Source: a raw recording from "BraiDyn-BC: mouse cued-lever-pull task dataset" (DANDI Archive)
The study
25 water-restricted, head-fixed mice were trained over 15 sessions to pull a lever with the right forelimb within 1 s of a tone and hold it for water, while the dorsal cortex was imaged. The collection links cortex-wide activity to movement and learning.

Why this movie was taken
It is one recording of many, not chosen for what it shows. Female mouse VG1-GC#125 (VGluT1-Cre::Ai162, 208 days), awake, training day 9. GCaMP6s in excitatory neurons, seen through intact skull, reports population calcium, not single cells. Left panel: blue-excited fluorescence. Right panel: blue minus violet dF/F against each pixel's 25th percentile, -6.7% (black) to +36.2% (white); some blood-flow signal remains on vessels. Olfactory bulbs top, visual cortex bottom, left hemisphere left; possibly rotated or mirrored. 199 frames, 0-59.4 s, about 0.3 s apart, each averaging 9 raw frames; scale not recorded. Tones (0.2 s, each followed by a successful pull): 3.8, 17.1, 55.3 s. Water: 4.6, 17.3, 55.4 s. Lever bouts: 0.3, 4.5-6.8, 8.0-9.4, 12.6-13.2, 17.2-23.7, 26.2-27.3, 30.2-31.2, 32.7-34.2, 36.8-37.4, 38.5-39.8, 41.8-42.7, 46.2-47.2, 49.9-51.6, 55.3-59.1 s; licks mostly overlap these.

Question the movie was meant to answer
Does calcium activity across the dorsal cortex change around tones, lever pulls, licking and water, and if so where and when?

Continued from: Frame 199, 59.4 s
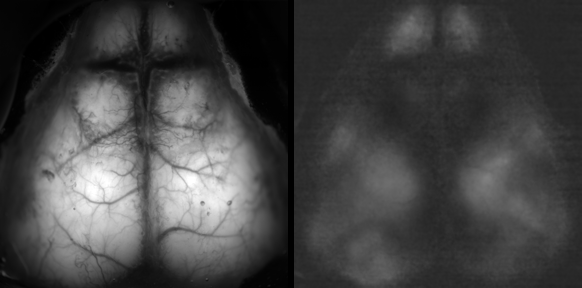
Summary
VGluT1 excitatory neurons form connected frontal motor, somatosensory, midline and visual areas, whose pooled firing GCaMP6s reports slowly. Over the minute, cortex cycled between quiet and largely bilateral activity. Around lever bouts, cued or not, frontal-lateral cortex usually peaked about 0.6 s after onset (5.1, 13.2, 26.7, 42.3 s). Paired somatosensory-to-parietal patches rose with it or just after, peaked about 1 s after onset and often outlasted it (6.9, 13.8, 27.9, 42.9, 57.0-57.9 s), fitting motor command followed by limb or postural feedback.

Brief bursts at 15.6, 46.2 and 54.3 s filled frontal and lateral cortex to about 25-35% for under a second, with nearly the same map each time. Raw fluorescence rose equally and the brain barely moved, so they are probably real synchronous firing; two had no lever movement. A narrower frontal-lateral flare (49.2 s) followed a bilateral visual flare (48.9 s). Deep quiet followed some episodes (16.5, 26.1, 54.9 s). Medial frontal and retrosplenial cortex sometimes stood out together (12.0, 25.5, 41.4, 44.4 s), and visual cortex flared separately (3.3, 21.3 s).

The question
This movie answers it partly. Cortical activity changes around lever bouts: averaged over 13 bouts, frontal cortex rose to about 10% by 0.6 s and the patches to about 12% by 0.9-1.2 s, from near baseline. Uncued bouts show this too, so tone and water are not required. No distinct tone response appears: cortex was quiet or still falling at or around each tone (to 4.2 s; 16.8-17.1 s; 54.9-55.2 s), and posterolateral cortex stayed low at 55.5-56.1 s. Water and licking cannot be separated from the pull. Responses varied, and bursts occurred without pulls. Vessel signals mark some bouts (26.4, 55.5 s). One session cannot show learning.

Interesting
1. The stereotyped bursts resemble, in size, brevity, symmetry and anterolateral focus, epileptiform events described in some GCaMP6 mouse lines (PMC5604087); similar bursts occur in this mouse's resting recording before training. Normal arousal or face movement could also cause them. Confidence is high that they are not brain motion, low for their cause. Test with field potentials and face video.

2. The patches, bilateral despite a right-forelimb task, followed whole-body load (r about 0.7 over 2 s bins), whereas frontal cortex did so weakly (about 0.3). They may report bracing. When the body was still they fell and midline areas stood out (11.4-12.0, 40.5-41.4, 44.4 s), perhaps a resting network. Confidence is moderate. Test with limb mapping, paw-force video and local block of limb sensation.

3. The olfactory bulbs tended to be lowest about 0.6 s after bout onset and to rise by 1.5-2 s, so they do not run wholly independently of the task. Bulb activity is known to change with sniffing without odour (PMC3610170), so pulling and licking may interrupt sniffing. Confidence is moderate for the timing and low for the cause. Test with a nasal airflow sensor and a calcium-insensitive fluorophore.

